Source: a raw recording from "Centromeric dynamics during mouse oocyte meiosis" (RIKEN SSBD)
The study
Confocal time-lapses of mouse oocytes in meiosis, on SUMO, PIAS ligases, Sgo2 and PP2A at centromeres, and on centromeric cohesion.

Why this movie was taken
It is one of several recordings in a set comparing dominant-negative PIAS tethered to kinetochores (through CENP-C) by a cleavable or a non-cleavable fragment of Rec8, a meiotic cohesin subunit that separase can cut. This oocyte has the version named non-cleavable (nc; "mut" in the file name). Left panel: green, mNeonGreen on the fusion; magenta, H2B-mCherry (chromosomes); maximum projection of 10 planes 2.6 µm apart, so depth is lost. Right panel: transmitted light, middle plane only. Field 30 µm, 0.119 µm per pixel; 147 frames about 6.02 min apart, 0 to 879 min, with 5 missing frames shown black. The meiotic stage at the first frame is not recorded. Jumps of the whole field are probably the microscope re-centring. Contrast is fixed per channel for this movie alone, so weak signal may be mostly background; bleaching is uncorrected. The recording was not chosen for what it shows.
Question the movie was meant to answer (inferred from the record): with the non-cleavable tether, where is the fusion over time, and how do the chromosomes behave during meiosis?

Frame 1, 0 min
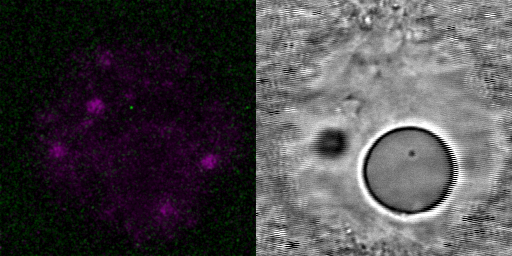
This mouse oocyte is probably still in prophase I arrest with its germinal vesicle (nucleus) intact. H2B-mCherry is spread faintly through a rounded region about 23 µm wide, as expected for decondensed chromatin, and a nucleolus about 11 µm across sits within it, with a smaller dark body beside it, perhaps a second nucleolus. The few H2B foci are probably chromocentres, clusters of pericentromeric heterochromatin. H2B forms no clear ring around the nucleolus, although such rings mark many fully grown, competent oocytes.

When meiosis resumes, oocytes normally dissolve this envelope, condense their bivalents and align them on a spindle. At anaphase I, separase cuts Rec8 along the arms, while Sgo2-PP2A protects centromeric Rec8, so sister chromatids stay paired until meiosis II. SUMO ligases of the PIAS family act in this centromeric setting, and here a dominant-negative PIAS is targeted to kinetochores through CENP-C. Its Rec8 linker is meant to resist separase, so the fusion should stay at kinetochores through anaphase, whereas a cleavable linker could release it.

The fusion shows no convincing kinetochore pattern yet, probably because the envelope keeps it out. The faint mNeonGreen signal in the cytoplasm is about three times that inside the nucleus, so some fusion seems to have been made but not imported, although cytoplasmic autofluorescence could add to it. A single mNeonGreen speck, not on a chromocentre, could be noise.

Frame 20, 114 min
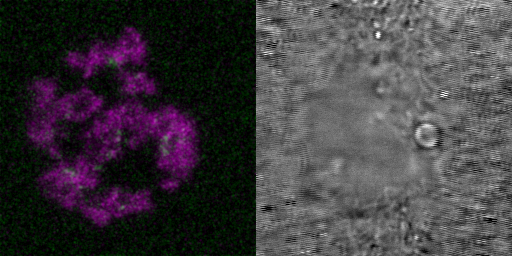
The oocyte has resumed meiosis and its germinal vesicle envelope has stopped acting as a barrier, so it was competent despite lacking a clear H2B ring around the nucleolus. Condensation came first: from about 60 min, H2B-mCherry gathered into brighter, patchier masses while the envelope outline and large nucleolus were still intact. The nucleolus still stood at 102 min, had collapsed to a formless patch by 108 min and was gone by 114 min, leaving a clear area with granular cytoplasm at its edges and only an indistinct outline. This fits rising CDK1 activity, which in oocytes drives condensation, lamina disassembly and nucleolar dispersal. The small round body left beside the clear area could be a nucleolar remnant or a vesicle.

The fusion entered over the same minutes. Its faint cytoplasmic signal stayed out of the nucleus until 102 min, began to fill it at 108 min and was nearly even across it at 114 min, when faint mNeonGreen foci appeared within several chromosome clumps. This is the first plausible centromeric loading, and its coincidence with envelope failure favours entry of fusion already made over slow build-up of expression. Individual kinetochores cannot yet be resolved.

The chromosomes form thick clumps separated by gaps, still spread over 20 µm or more, with no plate or recognisable spindle.

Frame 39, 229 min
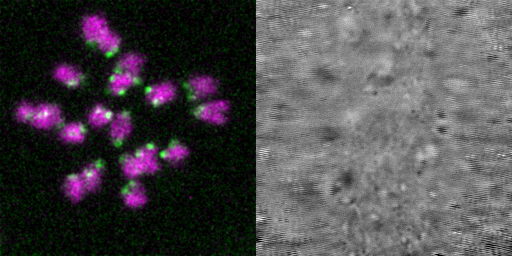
The oocyte has separated its condensed chromatin into distinct bivalents and loaded the fusion onto their kinetochores. Loading was abrupt: faint mNeonGreen patches at 114 min became sharp foci at chromosome ends by 132 min, half of the rise coming by about 120 min and a plateau by about 150 min, as expected for CENP-C targeting on telocentric mouse chromosomes. It followed directly on the filling of the nuclear area with cytoplasmic signal, which favours fusion reaching centromeres as the envelope fails over slow build-up of expression.

A wrinkled boundary stayed around the clear area until about 193-199 min and was gone by 211 min. Because the fusion had already passed it, this boundary was probably leaky envelope or its membrane remnants rather than an intact barrier.

H2B-mCherry then brightened as the bivalents compacted. They drew in slightly by 151 min and spread to about 25 µm by 229 min, many with kinetochores inward and arms outward. In mouse oocytes this arrangement arises as bivalents move to the surface of a growing microtubule mass in prometaphase I, probably the case here, though microtubules are unlabelled. No plate has formed. The slightly dimmer foci may reflect bleaching.

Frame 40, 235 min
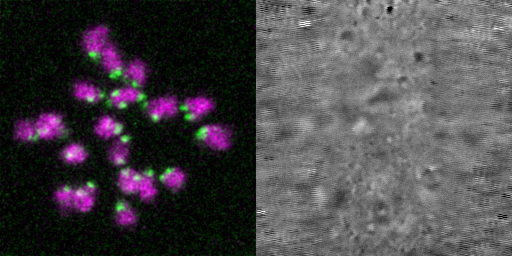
The oocyte remains in prometaphase I: individual bivalents are shifting and turning, but the set is not congressing. Most of the group moved together by about 2 µm, which could be re-centring or drift, so only the differences between neighbours, about 1 µm, say much about the chromosomes. Those slow shifts probably reflect brief, unstable contacts with microtubules. In mouse oocytes, stable end-on kinetochore attachments normally form late.

The bivalents still span about 25 µm. Several peripheral ones point both visible fusion foci inward with their arms outward, so homologous kinetochores are not yet drawn to opposite ends. A faint bivalent near the middle may be an exception, with a focus at each end, though projection cannot prove bi-orientation.

The fusion stays concentrated at the kinetochores. Individual foci brighten or dim as bivalents tilt, and their overall strength has not fallen further, so the dimming I tentatively put down to bleaching may partly be sampling in depth.

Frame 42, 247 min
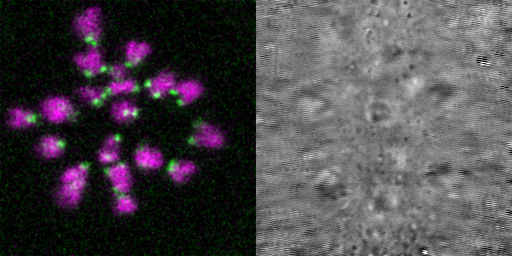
The oocyte is still in prometaphase I, and its bivalents are changing partners and tilt without congressing. The whole set shifted by about 2 µm, probably mostly drift or re-centring. Beyond that, neighbours moved up to roughly 2 µm relative to each other: a crowded column below the centre loosened, and the touching pair at one edge separated. The set still spans about 25 µm, so these moves look local and undirected, as expected from short-lived lateral microtubule contacts.

Most outer bivalents keep their fusion-marked kinetochores inward and arms outward. One central bivalent now lies as a slender bar with a focus near each end in both later frames. That could be early stretching between homologous kinetochores, but a neighbour's foci crowd one end and projection could mimic the arrangement. The faint bivalent I flagged earlier also still shows separated foci, again without proving bi-orientation.

The fusion stays at kinetochores, with no sustained loss beyond the flicker of individual foci.

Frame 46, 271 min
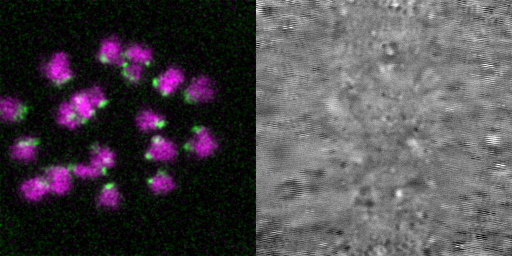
The oocyte is still in prometaphase I, but its bivalents are becoming more ring-like, with most around the outside and a sparser middle. The outermost bivalent of one radial pair moved in by about 3 µm and slid beside its partner, while the opposite edge crept in by about 1 µm. That axis shrank from about 24 to 20 µm; the width hardly changed. This resembles the prometaphase belt that mouse oocytes build around a forming spindle, though projection and unlabelled microtubules leave that tentative. No plate has formed.

The slender central bivalent kept a fusion focus at each end until 265 min, even as it moved, which strengthens the case for stretched homologous kinetochores. Two neighbours then overlapped it. A second bar with end foci appears near the lower edge at 271 min, but adjacent kinetochores could be contributing. Most peripheral bivalents still point their kinetochores inward, with the fusion retained there.

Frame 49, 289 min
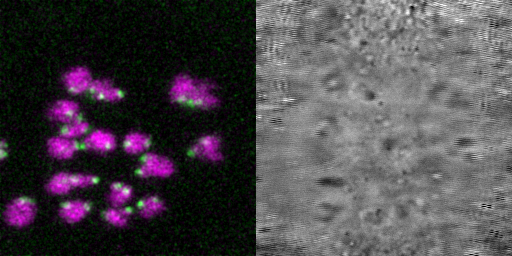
The oocyte is still in prometaphase I, but its bivalents are regrouping unevenly rather than settling into the belt I proposed. The whole set drifted together by roughly 2-3 µm, probably mostly re-centring. Relative to it, the paired bivalents at the top swung away from the pair on the right by 277-283 min, widening that gap from about 4 to 9 µm, while those on the left crowded together. A tilting ring seen in projection could look similar, so the belt reading is weaker, not excluded.

The second slender bar is more convincing: it stood clear of its neighbours at 277 min with a fusion focus at each end, before overlapping one by 289 min. A small central bivalent also shows opposed foci at 277 and 289 min. Some homologous kinetochores are probably being drawn apart, perhaps along similar axes, whereas the right and lower-left bivalents still face inward. The fusion stays on kinetochores.

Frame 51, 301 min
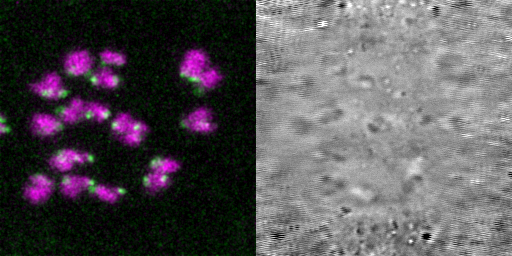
The oocyte stays in prometaphase I, but its bivalents are increasingly lining up their homologous kinetochores along a similar axis without gathering on a plate. The whole set shifted by nearly 3 µm, probably mostly re-centring or drift, and its spread hardly changed.

Against that shift, the lower bivalents exchanged neighbours by 295 min. One moved beside the bivalent to its left and by 301 min is a slender bar with a fusion focus at each end, while the other two came to overlap. The bivalent it joined has kept its foci on opposite sides throughout, as the small central one did until a neighbour overlapped it by 301 min. These foci separate roughly across the field, suggesting a common pulling axis from a polarising spindle, though projection cannot prove bi-orientation and microtubules are unlabelled.

The bivalents on the far right and left still point kinetochores inward, so attachment is probably uneven across the set. The fusion remains at kinetochores, with no sustained loss.

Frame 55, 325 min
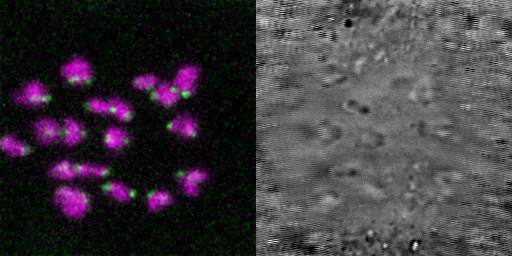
The oocyte remains in prometaphase I, with bivalents still changing partners and no plate forming. The small top bivalent travelled toward the upper-right pair, fastest in the first 6 min, closing the gap from about 9-10 to 5 µm while its former partner moved into the central group. Members of this pair parting ways argues that a rigid tilt of a ring cannot explain all the regrouping. The overlapping lower-right bivalents also separated.

Some homologous kinetochores are nevertheless holding opposite positions. Two slender bivalents, one at lower left and one below centre, largely keep fusion foci near their ends, about 3-4 µm apart, through these exchanges. The far-right bivalent, which I had described as facing inward, shows foci on opposite sides by 319-325 min. This fits gradual, probably piecemeal acquisition of microtubule pulling from both sides, though projection cannot prove bi-orientation. The upper-left bivalents still face inward, and the central ones keep changing orientation. The fusion remains at kinetochores.

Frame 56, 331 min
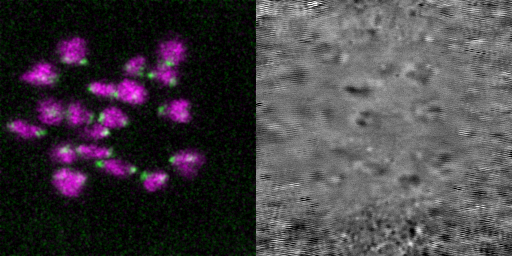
The oocyte is still in prometaphase I, but more of its bivalents now look pulled from both sides along a shared axis. The set moved together by about 2 µm, probably mostly re-centring. Against that, the left-edge bivalents and those on the right crept inward by about 0.5-2 µm, shortening the group along that axis. This could be the start of congression, but one interval cannot separate it from earlier back-and-forth moves.

The bivalent below centre went from about 3 to 4 µm between its end foci, which now jut beyond the H2B signal, as kinetochores under poleward pull would. Tilting into the plane could also contribute. The central bivalent's foci took clearer opposite positions, and the far-left one shows both ends now that it lies fully in view. The far-right one keeps a protruding inner focus, but its outer focus has become indistinct, so its opposed arrangement is unsettled.

A dim bivalent appeared beside the central one, probably from underneath it or from outside the sampled depth. The fusion remains at kinetochores.

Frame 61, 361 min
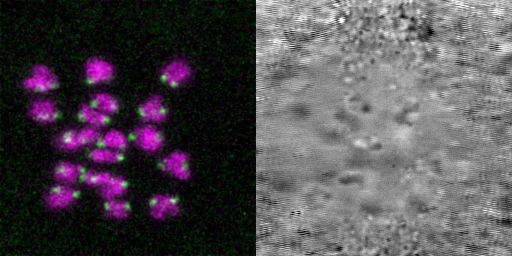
The oocyte remains in prometaphase I, but its bivalents have begun to draw together along the axis their kinetochores share. The inward creep I noted at 331 min did not continue at first: the set stayed about 22-23 µm wide through 349 min, then narrowed to about 20 µm by 361 min, mainly as the outer left and right bivalents closed in. Its height held near 19 µm, so this looks directional and may be early congression, though two intervals cannot rule out another fluctuation.

Several bivalents now form a loose central column with fusion foci on opposite sides, and the two lowest bivalents do the same. The far-right bivalent showed a clear outer focus from 343 min, supporting the opposed arrangement I had left unsettled. Balanced poleward pull would produce this, but projection cannot prove it.

The top and upper-right bivalents still face inward, and the upper-right one separated from its partner by 361 min. No plate has formed, and the fusion remains at kinetochores.

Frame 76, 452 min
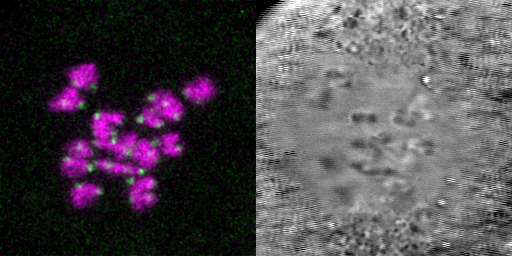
The oocyte is still in prometaphase I, congressing its bivalents only partially. The two right-hand outliers joined the main group first: the lower one reached its neighbours by 373 min and the far-right one by 391 min. A left-edge bivalent entered the centre by 409 min. The set narrowed to about 18 µm but was back near 20 µm by 433-452 min, so the earlier narrowing was not steady congression.

The centre is more crowded, and several bivalents lie as parallel bars with fusion foci near opposite ends, consistent with bipolar pulling along one axis. One bar below centre now spans 5-6 µm, perhaps stretched, though two bivalents end to end could look the same. The top-left pair still points kinetochores inward, and the top-right bivalent repeatedly joined and left its neighbours, suggesting unstable attachment.

No plate has formed over 5 h after the envelope began to fail, somewhat longer than the roughly 4 h given for congression in mouse meiosis I (PMC6680117). Dominant-negative PIAS might delay it, but one oocyte cannot show this. The fusion remains on kinetochores but is fading slowly, to about two-thirds of its brightness just after loading, while H2B has not dimmed. Bleaching is the simplest reading, because oocytes with the cleavable tether fade similarly before anaphase.

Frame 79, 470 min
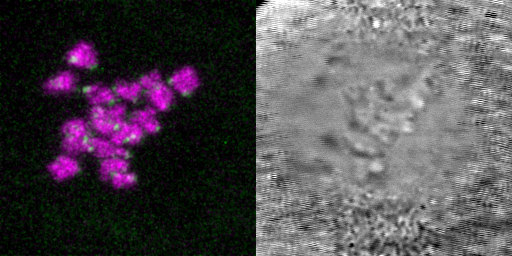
The oocyte is still in prometaphase I, drawing more bivalents into its central group while the outer ones stay weakly attached. The right-hand bivalent lost its gap from the centre by 458 min and stayed there. A slim bivalent came free of the upper centre at the same time and by 464 min lay as a bar leading into the upper-right cluster, which loosened into a row by 470 min. The set's width fell from about 20 to 18 µm, within its earlier fluctuation, so this is regrouping more than congression.

The long bar below centre shrank from about 6 to 5 µm and thickened, with a separate-looking end at 470 min. That weakens my stretched-bivalent reading in favour of two overlapping bivalents, though relaxation or tilting is possible.

The top-right bivalent parted from its neighbour and returned, kinetochores still facing inward, as probably unstable attachments would allow. The fusion persists at kinetochores; the lower-left bivalent's missing foci at 470 min probably reflect rotation or depth.

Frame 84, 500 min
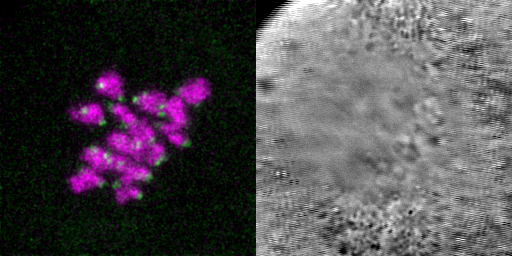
The oocyte is still in prometaphase I, but its bivalents are now aligning more consistently on one axis. At 476 min several came apart, opening gaps around the upper-central ones, and by 488 min they had crowded together again. From 494 min most of the inner bivalents lie as roughly parallel bars, many with a fusion focus near one or both ends. This axis slants across the earlier one, so the spindle may have turned, or pulling has become more even; microtubules are unlabelled.

At 500 min the main group forms a thick, oblique band roughly perpendicular to this axis, as an early plate would, but two frames cannot show that it will last. Along that axis the set has thinned from about 16 to 13 µm since 470 min, while its length has held near 19-20 µm, so the compaction is directional, as congression requires. The set and the cell edge also shifted together by about 3 µm, probably re-centring or drift. The two upper-left bivalents remain outside the band.

The fusion persists at kinetochores. A focus reappeared on the lower-left bivalent by 488 min, supporting rotation or depth rather than loss.

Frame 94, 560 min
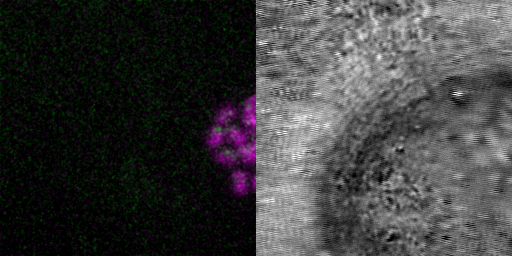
The oocyte has entered anaphase I. The early plate I saw at 500 min did not hold: one bivalent lay beyond the left side at 512-524 min and had rejoined its neighbours by 530 min, but the left part of the set then lagged behind as two arms. Only at 542 min had all the visible bivalents packed into one oblique band, with fusion foci along both long faces. By 548 min two similar chromosome groups lay about 11 µm apart along the axis across that band.

This fits abrupt separase cleavage of arm Rec8, releasing homologues to opposite poles, soon after the last bivalents aligned. The few separable chromosomes each hold about 6% of their group's H2B, close to the 5% expected of one dyad in twenty, so sisters probably left together. It comes a little over 7 h after envelope breakdown, in line with the roughly 8 h of congression and metaphase given for mouse meiosis I (PMC6680117), which weakens my suggestion of delay.

Fusion foci persist on the separated chromosomes at 548 min, some on poleward sides. They dimmed in proportion to H2B, so depth can explain it. This does not yet show resistance to separase, since cleavable-tether oocytes can also carry foci in the first anaphase frame and dim sharply in the next. At 560 min only part of one set is in view, probably because the field shifted. A curved boundary surrounds it, but polar body extrusion cannot be judged.

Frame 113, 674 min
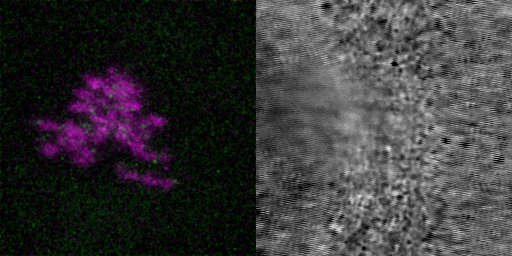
The oocyte has left anaphase I and is building its meiosis II configuration. At 590 min both chromosome sets were in view more than 20 µm apart, and the one that stayed in the field was a tight, round mass about 10 µm across until 608 min. By 620-626 min it was opening, and by 638 min it spread over at least 18 µm with separate H2B-mCherry rods, as expected when CDK1 activity rises again and chromosomes engage a new spindle. This came about 75 min after homologue separation, close to the 80 min reported from anaphase I to prometaphase II in normal oocytes (PMC6680117).

The other set reappeared at the field edge at 644-656 min inside a rounded outline, probably the first polar body. The set being followed lies outside that outline, in granule-free cytoplasm, so it is probably the oocyte's own.

At 656 min most chromosomes formed a column about 14 µm long, like an early plate, with outliers on both sides. It had become irregular by 674 min, so alignment did not hold. A slender rod now lies apart; at about 8 µm it is too long for one chromosome and is probably two or more end to end. Some outliers are much smaller, with 2% or less of the set's H2B, but dyads and single chromatids cannot be told apart from so few.

Dim fusion foci persist, though bleaching and depth prevent measuring how much remains.

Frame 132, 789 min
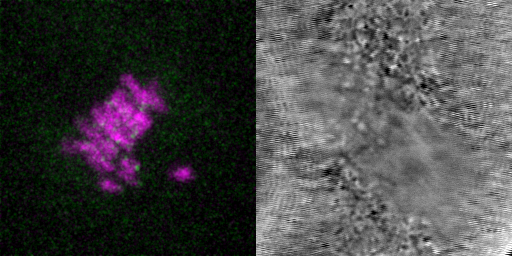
The oocyte is failing to hold its meiosis II chromosomes in alignment, and many of them are probably single chromatids. The main column kept shedding chromosomes: by 710 min outliers on both sides stretched the set to about 23 µm, and at 753 min several short rods still lay to one side. Most had joined an oblique band by 771 min, and by 789 min it was about 14 µm long and denser, with one clearly separate body 4 µm away. Normal oocytes complete this congression in about 70 min (PMC6680117); here it is unfinished after more than 2.5 h.

The isolated bodies typically hold about 2.5% of the set's H2B, less than half the 6% of the separable dyads at anaphase I. One chromatid in forty would give 2.5%, and isolated bodies in cleavable-tether oocytes usually hold more, about 4-7%. This favours loss of centromeric cohesion between homologue separation and now. Single chromatids cannot be pulled from both poles in a balanced way, which would explain the scattering. Small dyads, depth and overlap leave this short of proof.

The plate and the granule-free cytoplasm both turned, with the clear zone now running across the band. This fits an organelle-excluding spindle reorienting, though microtubules are unlabelled. The long rod seen at 674 min came apart into separate pieces by 680-692 min.

Faint fusion foci persist about 4 h after homologue separation.

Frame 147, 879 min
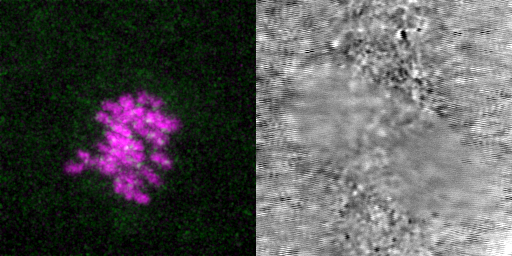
The oocyte is still in meiosis II at the end of the recording, pulling stray chromosomes back toward its spindle equator without forming a tidy plate. The 789 min plate did not last: by 795 min pieces lay on both sides, and the set spanned about 22 µm at 807 min. Strays kept it at 18-22 µm through 819-867 min, and it drew in to about 15 µm at 873-879 min, with only two short pieces projecting to one side. Some strays may instead have left the sampled depth.

From 819 min, many chromosomes lay as parallel rods that turned together, mostly pointing along the granule-free zone. This supports a spindle pulling along that axis, though microtubules are unlabelled. The strays again hold only about 2% of the set's H2B, so probable single chromatids remain the best explanation for repeated scattering; overlap prevents counting. Two cleavable-tether oocytes seen side-on at this stage hold plates about 7-9 µm thick, against about 13 µm here, and another non-cleavable oocyte scatters as this one does. The scattering therefore goes with the tether that should keep dominant-negative PIAS at kinetochores past anaphase I. No anaphase II appears, compatible with metaphase II arrest.

Faint fusion foci persist within the set over 5 h after homologue separation. Cleavable-tether oocytes show similarly faint foci in meiosis II, so their presence cannot demonstrate separase resistance; newly made fusion could have loaded later.

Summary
The oocyte began in probable prophase I arrest, with an intact germinal vesicle that excluded the fusion. It condensed its chromatin from about 60 min, and its nucleolus collapsed between 102 and 114 min as cytoplasmic fusion entered the nucleus. The fusion then concentrated at kinetochores between 114 and about 150 min, probably through CENP-C. A leaky envelope or its remnants stayed visible to about 195 min.

Through a long prometaphase I, bivalents first pointed both kinetochores inward, then increasingly held homologous kinetochores on opposite sides along a shared axis (from about 271 min, clearer at 331 min). This fits pulling from both poles by a maturing spindle, though microtubules are unlabelled. An oblique band formed at 500 min, loosened, and included all visible bivalents only at 542 min. Homologues had separated by 548 min, as expected when separase cuts arm Rec8.

The oocyte's own chromosome set was compact until 608 min and reopened from about 620 min, entering meiosis II. It then scattered repeatedly, and its stray bodies were about half the size of dyads, so many were probably single chromatids. No anaphase II appeared by 879 min, compatible with metaphase II arrest.

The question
The movie answers it partly. The fusion was cytoplasmic at 0 min, then marked kinetochores throughout prometaphase I (247, 331 and 500 min) while fading by about half, probably through bleaching since cleavable-tether oocytes fade alike. Dim foci persisted on separated chromosomes at 548 min and within the meiosis II set to 879 min. Three cleavable-tether oocytes also show faint foci in meiosis II, so persistence here does not demonstrate separase resistance, and the amount retained is unknown.

Chromosomes aligned unevenly but separated homologues a little over 7 h after envelope breakdown, a fairly normal time. Meiosis II alignment failed: strays held about 2-2.5% of the set's H2B, against about 6% for dyads at anaphase I. A second non-cleavable oocyte behaved the same way, whereas two cleavable ones held compact plates and a third, seen nearly face-on, had mostly dyad-sized bodies. This points to loss of centromeric cohesion after anaphase I onset with the non-cleavable tether, but few oocytes were compared, none lacked the fusion, and size is indirect evidence.

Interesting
1. Meiosis II chromosomes repeatedly left and rejoined the plate (656-879 min), and the strays are chromatid-sized. Dominant-negative PIAS held at kinetochores past anaphase I may weaken centromeric cohesion when it should still be protected. The scattering is fairly certain, single chromatids are likely, and the role of PIAS is tentative. Chromosome spreads with kinetochore counts and Rec8 staining at telophase I and in meiosis II, beside a ligase-competent fusion, would test this.

2. Anaphase I came within about 6 min of the first band containing all visible bivalents (542-548 min), after earlier incomplete bands. The spindle checkpoint may have waited for late attachments, but one oocyte cannot exclude coincidence. Imaging Mad2 and securin, with and without Mps1 inhibition, would test this.

3. The fusion was kept out of the nucleus until about 102 min and reached kinetochores within minutes of entering, before the wrinkled boundary vanished. Three other oocytes load it in the same order at different times after the start (about 35-85 min), so envelope failure is very likely the trigger, although regulated CENP-C binding could contribute. Holding oocytes in prophase arrest with a nuclear import signal on the fusion would separate entry from binding.

